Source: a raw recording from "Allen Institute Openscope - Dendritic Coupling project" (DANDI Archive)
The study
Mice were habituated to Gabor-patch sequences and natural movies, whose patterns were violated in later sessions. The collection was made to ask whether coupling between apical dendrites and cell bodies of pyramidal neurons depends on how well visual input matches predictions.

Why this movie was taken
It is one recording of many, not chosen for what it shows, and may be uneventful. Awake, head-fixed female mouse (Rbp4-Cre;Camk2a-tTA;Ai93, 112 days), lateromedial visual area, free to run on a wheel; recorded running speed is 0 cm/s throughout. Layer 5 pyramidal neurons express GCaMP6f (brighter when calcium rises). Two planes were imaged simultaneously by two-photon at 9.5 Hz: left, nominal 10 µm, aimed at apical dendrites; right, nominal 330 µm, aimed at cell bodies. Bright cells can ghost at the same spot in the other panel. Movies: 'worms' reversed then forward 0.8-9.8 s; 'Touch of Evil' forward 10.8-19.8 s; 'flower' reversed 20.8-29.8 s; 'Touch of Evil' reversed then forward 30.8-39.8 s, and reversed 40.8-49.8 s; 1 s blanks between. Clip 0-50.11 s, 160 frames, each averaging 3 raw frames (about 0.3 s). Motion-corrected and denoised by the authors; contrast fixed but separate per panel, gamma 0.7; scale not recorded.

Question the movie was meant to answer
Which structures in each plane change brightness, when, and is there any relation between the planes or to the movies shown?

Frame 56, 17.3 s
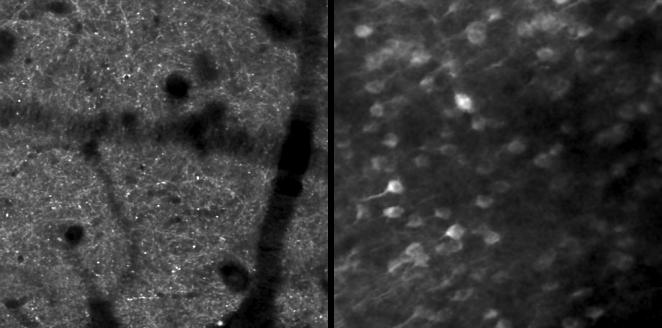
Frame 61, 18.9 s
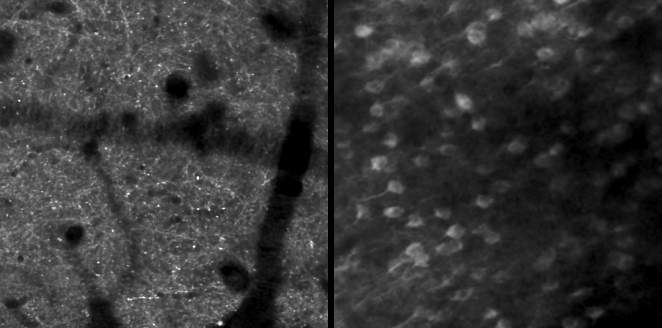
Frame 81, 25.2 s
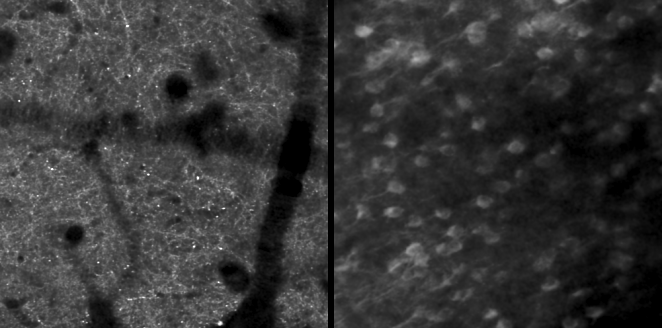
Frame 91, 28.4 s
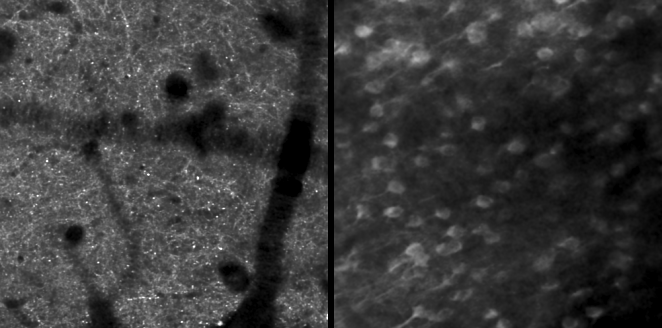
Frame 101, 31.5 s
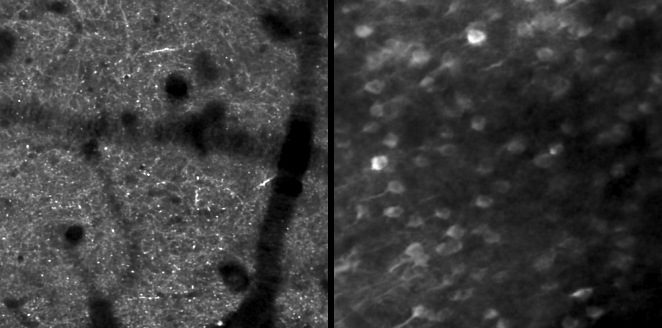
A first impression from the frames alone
Some layer 5 neurons may fire at the same scene of 'Touch of Evil' in both playback directions. Seen: the three strong surges of the tapering cell all fall within 'Touch of Evil' and none within 'worms' or 'flower'. It is bright from 16.1 to 17.0 s (5.3-6.2 s into forward play), surges at 34.0 s (3.2 s into the segment that starts reversed) and surges again at 43.8 s (3.0 s into reversed play). In a 9 s movie, 3.0-3.2 s into reversed play shows the content of about 5.8-6.0 s of forward play, so all three surges fall on nearly the same scene. The diamond-shaped soma flares at 17.0-17.3 s (6.2-6.5 s forward) and 43.5-43.8 s (2.7-3.0 s reversed, mirrored 6.0-6.3 s), but is weak near 34 s. The soma beside the dense cluster is bright at 17.3, 33.7 and 41.9-42.9 s, a looser match. The notes treated every segment as a single presentation, but this movie was shown three times. The two strongest deep clusters, 34.0-34.4 and 43.8 s, fall about 3 s into the two segments that begin reversed, so they may be scene responses rather than arousal. Inference: scene-selective, direction-tolerant visual drive. Against it: the persistent soma of 10.7-14.8 s, the crowded-group soma of 15.1 s and the soma bright at 14.8 s show no mirrored repeat. The match was found after the fact among many cells, and the time at which the 30.8 s segment switches direction is not given.

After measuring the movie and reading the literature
One cell marks a film scene, either direction
In one mouse, 1 of 3 nominated deep-layer visual neurons brightened near the same scene of a film clip in all three showings, forward and reversed, and 7 of 81 cells followed that timing more loosely, but with so few showings a visual cause is likely rather than proven.

A mouse sitting still watched short films. Touch of Evil came three times: forward, starting reversed and then turning forward, and fully reversed. A neuron that follows what is on screen should fire in reversed play at the mirror image of its time in forward play, so the two times add up to nine seconds plus twice the response lag.

Of the three nominated layer 5 cells, one does this in every showing. The tapering cell peaks 6.2 s into forward play and 3.3 s into reversed play (sum 9.5 s), and 3.6 s into the mixed segment. It is silent in the other films; 99% of its signal is in Touch of Evil. The diamond cell matches forward and reversed play only, and also fires in the flower film. The cell beside the cluster is about a second off.

Some tests went against the idea. Comparing only the rises, with cell identities shuffled, gave no significant match, although the test could have found three added cells. An onset count was at chance. A striking match in the dendrite panel came from counting the same dendrites many times.

Other tests favour it. After subtracting local background, 7 of 81 cell bodies (17 active in all showings) followed the mirrored rule. Shifting whole segments gave 0.28 on average, and 119 control combinations in four movies gave at most 2. The result held at every threshold tried. But the 7 cells form only about 4 independent groups, and moving the mirror axis by 0.4 s leaves 4. In another mouse (area AM), Touch of Evil matched mirrored, while a flower film that started forward matched unmirrored, as it should. A second recording of the first mouse gave only a weak repeat.

What is seen is timing. The visual cause is untested: each direction came once or twice, the switch time is not recorded, and pupil and gaze are missing. General arousal is an incomplete answer, since the largest population burst, at 28.7 s, left the tapering and diamond cells dark. Motion is excluded, and averaging or denoising could blur onsets but not create separate flares; the short excerpt is what leaves room for chance.

No paper on this dataset was found, and the record does not report this. The nearest work opened shows that mouse visual neurons prefer brief film segments and that V1 selectivity survives frame scrambling (PMC10619982). Tolerance to reversal is therefore expected; what is left is a layer 5 LM example. The decisive test is every repeat in the session, with the stimulus table.

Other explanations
1. Brain-state bouts about 3 s into the two segments that start reversed (about 20%). For: 6-7 onsets per second at 31-34 s, 5-7 at 41-43 s; neuropil peaks near 34 s; pupil not available. Two of the population peaks, 34.4 and 43.2 s, coincide with tapering-cell surges. Against: the largest population peak (28.7 s) and that at 7.2 s leave tapering and diamond cells dark (at most 0.01); rises correlate only 0.24 with the population. Running is 0.

2. Chance match picked from many cells (about 15-20%). For: three showings; onset count p 0.36; rise-based tests not significant. Against: control triplets, threshold sweep, second mouse.

3. Response to a reversed start or violation (about 10-15% for the tapering cell). For: 8 cells match directly between the two reversed starts v. 2.0 expected, though p is 0.09 under common shifts; the edge soma and (87, 34) lack a comparable forward event. Against: the tapering cell also fires in forward play and not in reversed flower.

4. Co-active groups mimicking a match. Different films can also match directly: rec_15985468 worms v. Touch of Evil, z 4.6-4.7 in somata and 3.7 in grouped dendrites. So z-scores alone are not proof.

5. Motion, ghost, averaging or denoising artefact (under 3%). Averaging 3 frames and denoising can blur onsets by about 0.3 s or more but cannot make separate 1-2 s flares about 10-17 s apart; no motion at the events. The 50 s excerpt does limit this to three showings, so excerpting makes chance more likely.

Rivals can coexist, so the numbers need not sum to 100.

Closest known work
PMC10619982 (opened), the nearest: mouse LGN, V1 and AM-PM units fire in brief 'movie-fields'; scrambling frame order barely changes V1 selectivity, and rearranged scrambled responses can match the continuous one. Same: response follows frame content more than order. Differs: spikes, many repeats, scrambling rather than reversal. Left as new: only a reversed-playback example in layer 5 LM somata, from three showings.

PMC8397750 (opened): V1 cells give sparse, time-precise episodes to a 30 s Touch of Evil clip. Differs: V1, no reversed playback found in the passages read.

PMC10860604 and PMC10192216 (opened): somata and dendrites with pattern violations; no natural films in the passages read.

PMC6974354 (abstract only): layer 5 soma-dendrite coupling; different question.

Searches for forward v. time-reversed film responses gave no direct match in the open literature.

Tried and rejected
- Cell-shuffled rise-based similarity of somata: not significant in the main movie. In rec_15984290 it was (z 3.1, p 0.003), in rec_15985815 not (z -0.4).
- Left-panel mirrored match: in the main movie z 4.4 became 0.9 after grouping 389 ROIs into 62; rec_15985815 gave 2.3, then 0.6 grouped; rec_15984290 gave -2.4, ungrouped. The match of the two reversed starts survived grouping (z 3.3, p 0.003), but a pair of different films elsewhere reached 3.7.
- Onset triple count: p 0.36.
- Unrelated pairs also topped their other lags at the mirror axis in rec_15985815 (7 v. 5 and 5 v. 4), so its 8 v. 5 is weak.
- Diamond soma as a three-showing case: rejected. Soma beside the cluster: loose.
- A first count of 9 included two cells silent in one showing; an amplitude floor gave 7.
- The switch time in the mixed segment could not be recovered.
- The last literature search was refused, limit reached.

